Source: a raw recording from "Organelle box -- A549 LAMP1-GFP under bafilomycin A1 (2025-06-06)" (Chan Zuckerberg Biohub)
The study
Live human lung adenocarcinoma A549 cells, endogenously GFP-tagged at LAMP1 (a lysosome marker), were given bafilomycin A1 (5 or 50 nM), which blocks lysosomal acidification, or the vehicle DMSO. Imaging began about 3 h or 20 h after treatment, with nine fields per condition.

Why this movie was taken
It is one field of well 06 (uninfected, 50 nM bafilomycin A1 given 3 h before the first frame), one of many recorded to compare doses, vehicle and treatment times. It was not chosen for what it shows and may be uneventful. Top left: LAMP1-GFP; top right: brightfield, one plane; bottom left: nuclear stain; bottom right: merge, GFP green and nuclei magenta. Spinning-disk confocal, 0.349 µm per pixel. Only four frames, at 3, 4.65, 5.65 and 6.65 h after treatment, so there is no pre-treatment frame and cells can move, divide or detach unseen between frames. GFP is a maximum projection that may not span the cells' whole depth. Fluorescence is shown at fixed contrast with gamma 0.7; the brightest parts can saturate. Bleaching, drift and focus are uncorrected. Fields of one well may overlap.

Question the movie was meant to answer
Do the number, size, brightness or position of LAMP1-GFP structures, or the cells themselves, change between 3 and 6.65 h after 50 nM bafilomycin A1, and if so how?

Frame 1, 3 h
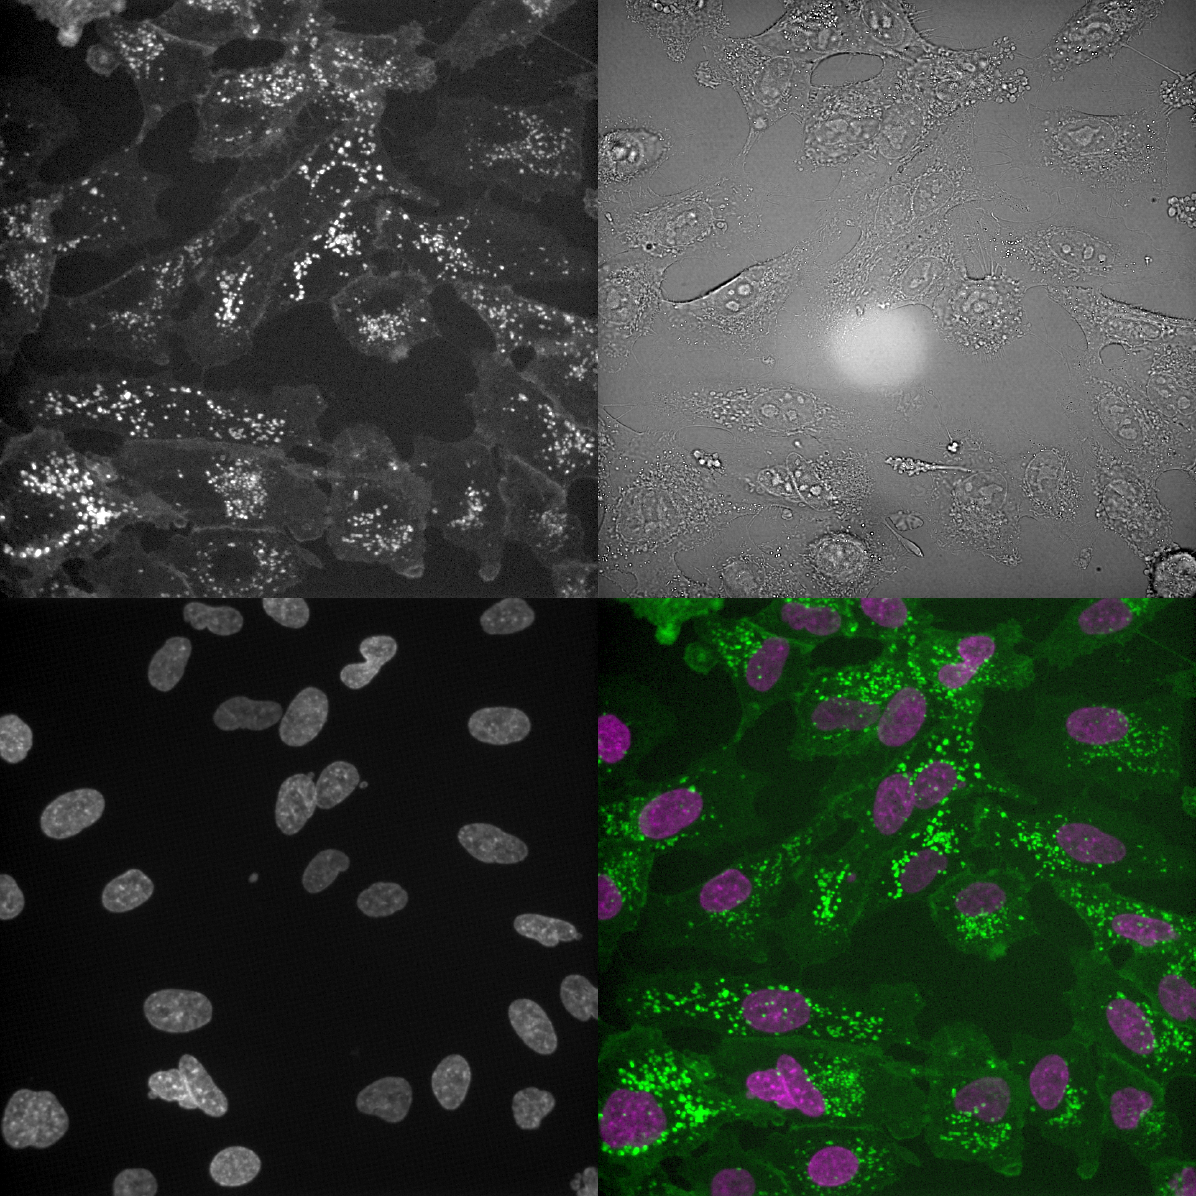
These A549 lung carcinoma cells carry GFP on their own LAMP1, a heavily glycosylated protein of the late endosome and lysosome membrane. Normally the V-ATPase pumps protons into these organelles, activating hydrolases that digest endocytosed and autophagic cargo, while microtubule motors move them between the cell centre and periphery. Bafilomycin A1 blocks the pump. In HeLa cells it abolishes acid-dye staining of vesicles within 30 minutes (PMC12563051), and in other cells it impairs autophagosome-lysosome fusion (PMC9701069); the experiment asks how the LAMP1 compartment responds.

Three hours into 50 nM drug, the cells remain mostly spread, with intact interphase nuclei and no obvious mitotic figures. LAMP1 marks many discrete puncta, crowded beside the nucleus in some cells and strung along the cytoplasm in elongated ones. Fainter LAMP1 outlines cell edges, consistent with a small plasma-membrane pool. Cells differ widely: one large cell holds especially bright, coarse puncta, while neighbours have finer ones. An upper cell with a folded nucleus carries clusters of round bodies at its edge, probably blebs. Lobed nuclei, two pairs of closely apposed nuclei and small DNA bodies, probably micronuclei, suggest the genomic instability common in carcinoma lines.

The pump should already be inhibited, but LAMP1 reports membrane, not pH. A vehicle field at the same time also has plentiful puncta of similar apparent size and cells with such round bodies, so nothing here can yet be called a drug effect; this is the baseline for later change.

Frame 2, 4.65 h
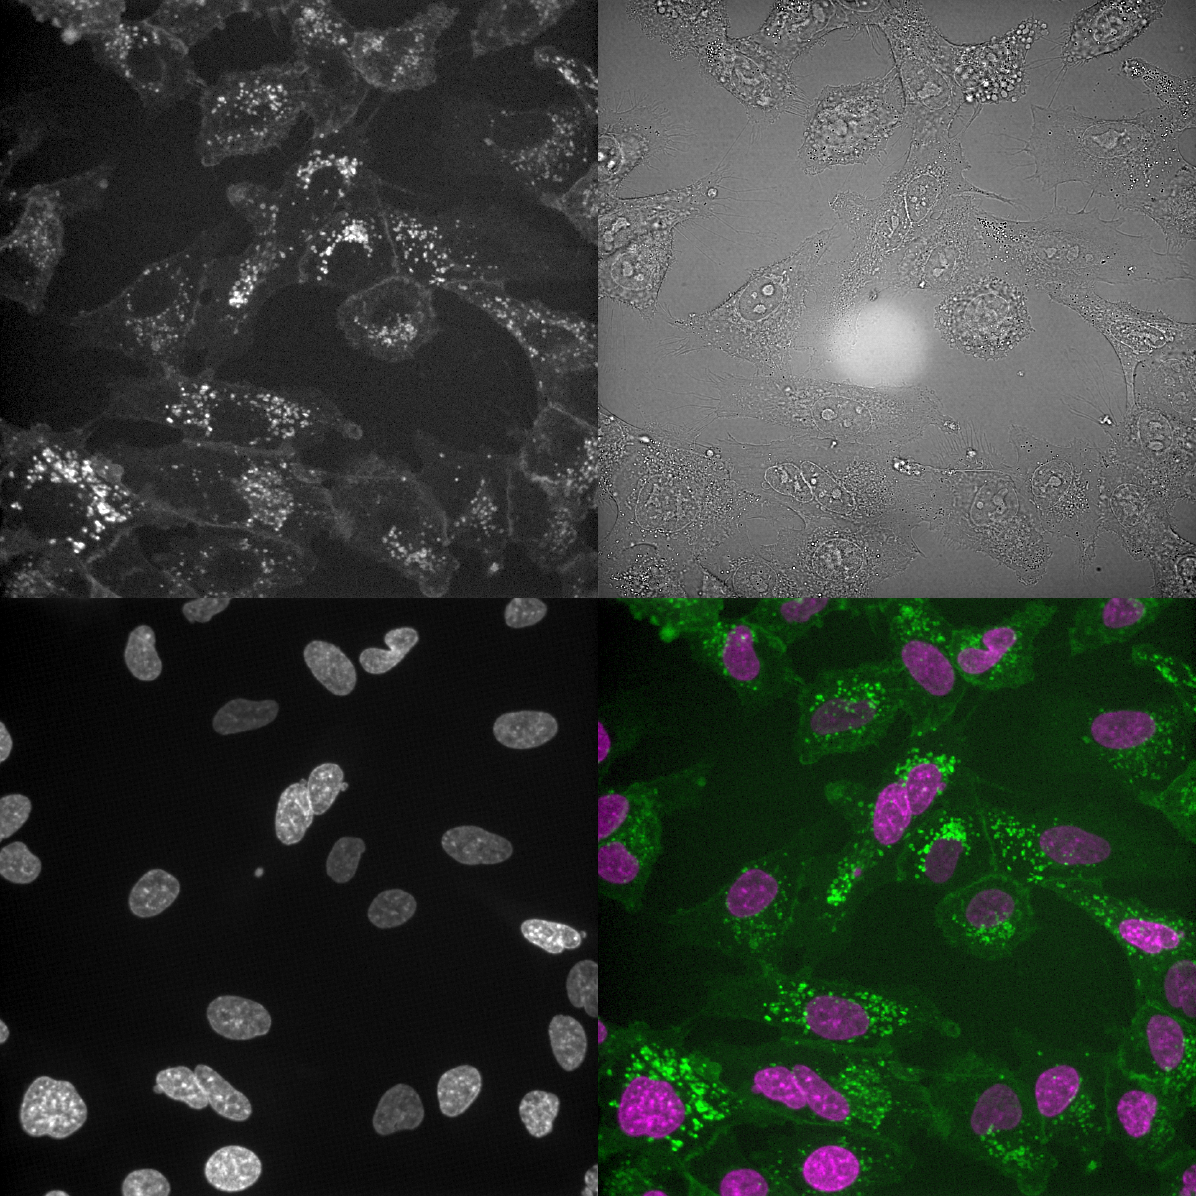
The cells keep crawling and reshaping, and in several of them the lysosomes have gathered toward the nucleus. In two central cells, LAMP1 puncta now form compact caps against the nuclei. One of these was already half gathered at 3 h, and its typical punctum moves from about 2.5 to 1.4 µm from the nuclear edge; in the other the change is from about 5.0 to 3.6 µm, though an overlapping neighbour may have added outlying puncta earlier. The elongated cell below them has moved nearly a nuclear length, and its zone of puncta has shrunk from about 76 to 47 µm, now flanking the nucleus. Dynein-driven inward transport may be outweighing outward movement; in other work, starvation and cholesterol-induced lysosomal stress shift this balance (PMC5691037). Retraction of cell ends could also sweep lysosomes inward. A small inward shift also occurs in a vehicle field over this interval, so I cannot credit bafilomycin.

The response is uneven: the large cell keeps its coarse, bright lysosomes, while many others look finer or dimmer. The vehicle field dims too, so bleaching or focus is the likelier explanation. There is no general swelling. Nuclei remain interphase, with no clear mitosis or death. The upper cell with the folded nucleus is now covered in round bodies, but LAMP1 forms no matching rings around them.

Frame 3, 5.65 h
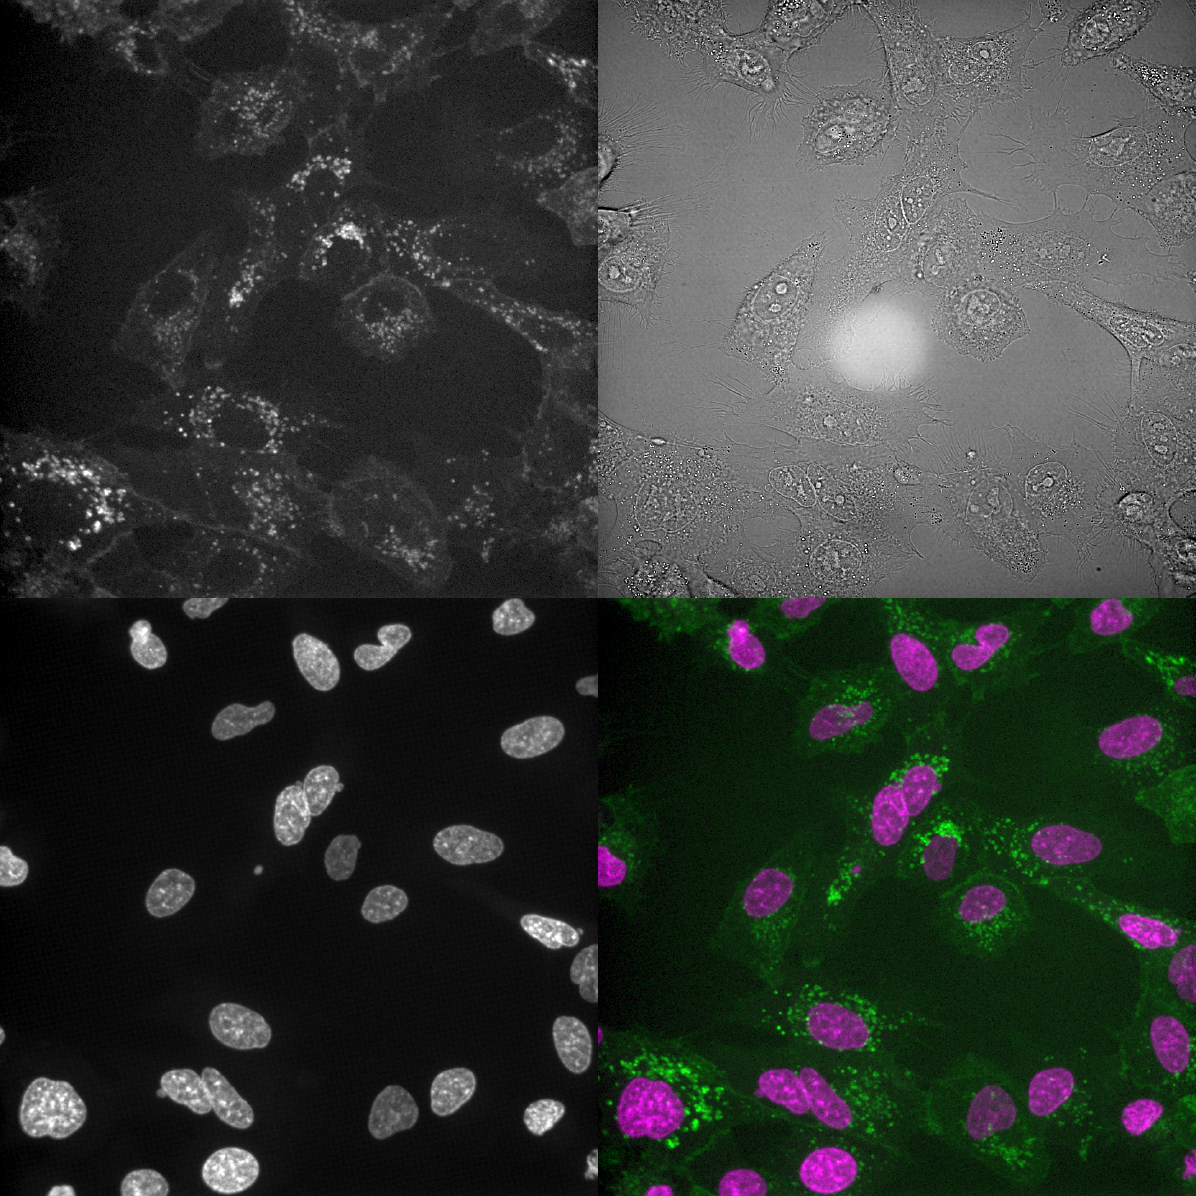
The inward gathering of lysosomes persists without becoming general. The two central cells keep their juxtanuclear caps, so these are maintained for at least an hour. The elongated cell below them has shortened, its LAMP1 zone has shrunk to about 38 µm, and its puncta now nearly ring the nucleus. That fits lysosomes being carried in by the retracting cell body as well as motor transport, which weakens a purely dynein-driven reading. The rounded cell nearby looks flatter, and its puncta are less tightly packed, but most still lie on the same side of its nucleus, so the cell's lysosome polarity holds.

LAMP1-GFP is dimmer in most cells, at puncta and faint cell edges alike, and a vehicle field dims to a similar extent, so bleaching or focus explains this better than selective lysosome loss. The nuclear stain instead brightens, in vehicle as well, probably because dye is still entering, so it does not test GFP stability. The large cell retains its coarse lysosomes, and no general swelling appears.

Many cell edges have drawn back, leaving fine retraction fibres. The upper cell with the folded nucleus does the opposite: it has spread and lost most of its round bodies, as expected if these were reversible surface blebs. Two other upper nuclei become more indented or folded, probably from mechanical deformation, with no evident mitosis or clear apoptotic fragmentation.

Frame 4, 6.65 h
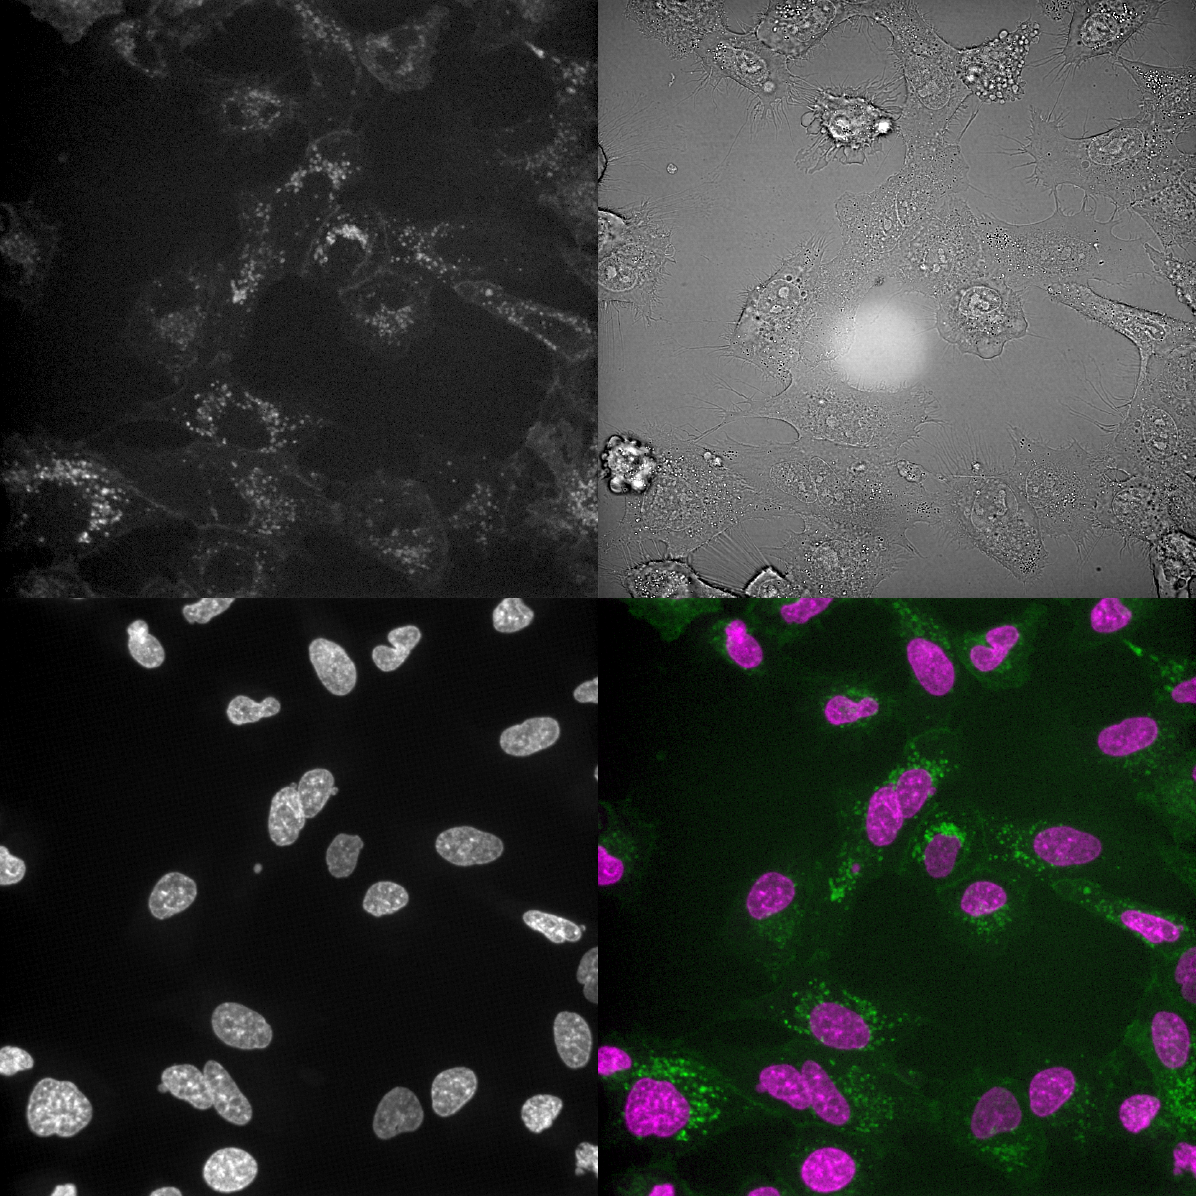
Several cells are now contracting and reshaping their surfaces, the clearest whole-cell change so far, while most neighbours remain spread. The upper cell with the elongated nucleus has pulled in, leaving retraction fibres, and its nucleus is about 30% smaller in outline, more pinched, and brighter by more than most neighbours; actomyosin compaction probably contributes, on top of a stain that is still rising generally. At the lower edge, cells have drawn up on taut retraction fibres. The cell with the folded nucleus has narrowed again and regained the round bodies it carried at 3 and 4.65 h and mostly lacked at 5.65 h. These could be membrane blebs or vacuoles, but LAMP1 forms no matching rings, so swollen lysosomes are not supported. A strongly blebbing cell has entered at the left edge with an unfragmented nucleus; it may be stressed or in early apoptosis, but death is not established. Bafilomycin need not be the cause: in a vehicle field imaged from 20 h, most cells round up and bleb over the same sequence of frames, so imaging or culture stress is possible.

Lysosomes still show no general swelling. One central cell keeps its tight juxtanuclear cap, and the rounded cell's puncta remain packed on one side of the nucleus. LAMP1-GFP dims further in most cells, again probably from bleaching or focus.

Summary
Lysosomes need V-ATPase proton pumping for digestion, while motors and cell shape determine their location. Bafilomycin should already be inhibiting the pump at 3 h, but LAMP1-GFP reports the organelle membrane, not pH. At 3 h, A549 cells held numerous puncta, some strung along elongated cytoplasm. By 4.65 h, puncta had gathered beside the nucleus in several cells, including two central cells with compact caps. At 5.65 h the caps persisted, and a shortening cell's lysosomes nearly ringed its nucleus; its LAMP1 zone shrank from about 76 µm at 3 h to 36 µm at 6.65 h. The rounded cell's puncta stayed on one side of its nucleus throughout. One cap stayed tight to the end.

LAMP1-GFP dimmed progressively without general lysosome swelling. Many cell edges drew back from 5.65 h. By 6.65 h one upper cell had contracted sharply and a blebbing cell lay at the left edge. Another upper cell carried round bodies at 3 and 4.65 h, mostly lacked them at 5.65 h, and regained them at 6.65 h.

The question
The movie answers partly, and vehicle and other-dose fields help. Position changed in some cells, mainly between 3 and 4.65 h. Across the field the typical punctum moved from about 4.4 to 3.4 µm from the nearest nucleus, but one 3 h vehicle field shifted too, from about 5.9 to 4.3 µm, and loss of dim peripheral puncta could contribute to both. The brightest LAMP1-GFP fell by about 60%, against about 55% in that vehicle field, so bleaching or another imaging effect is likelier than a drug effect. The nuclear stain about doubled, as it did in vehicle, and therefore cannot serve as a brightness control. Once dimming is allowed for, I found no clear change in number or size: the large cell kept about 80 resolvable puncta of about 2.2-2.4 µm apparent diameter. Crowding and blur limit this, so small changes remain possible. The cells moved and reshaped, most strongly at 6.65 h, with no visible mitosis or established death. Most cells in a 20 h vehicle field also rounded and blebbed, so bafilomycin is not required for that. No change here can be assigned to bafilomycin; single fields and the lack of pre-treatment frames limit the comparison. One 50 nM field imaged from 20 h shows fainter, more scattered puncta against stronger edge and diffuse LAMP1 than its vehicle field, so a drug effect may need longer, although that field is also more crowded.

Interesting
1. The upper cell's round bodies come and go over hours while its nucleus stays folded and intact, and the cell spreads wider when they are absent. This could be reversible blebbing or vacuolation rather than dying. Similar bodies occur on vehicle-treated cells, so bafilomycin is not needed for them. I am fairly sure of the recurrence, but not of the cause. Minute-scale imaging with membrane and fluid-phase dyes, with vehicle and a ROCK inhibitor, would separate these.

2. A small DNA body stays beside an elongated LAMP1 cluster, apart from the main nuclei, in all four frames. It could be a micronucleus, or DNA-containing debris being held in or near lysosomes. The proximity is clear, but containment is unknown. Z-stacks with lamin, cGAS and LC3 staining would test it.

3. Two pairs of nuclei remain closely apposed from 3 to 6.65 h despite surrounding movement. They may belong to binucleate cells after failed cytokinesis, though tightly adjoining cells are possible; my confidence is low to moderate. A membrane marker and earlier lineage imaging would decide, and could show whether such cells carry more lysosomes.

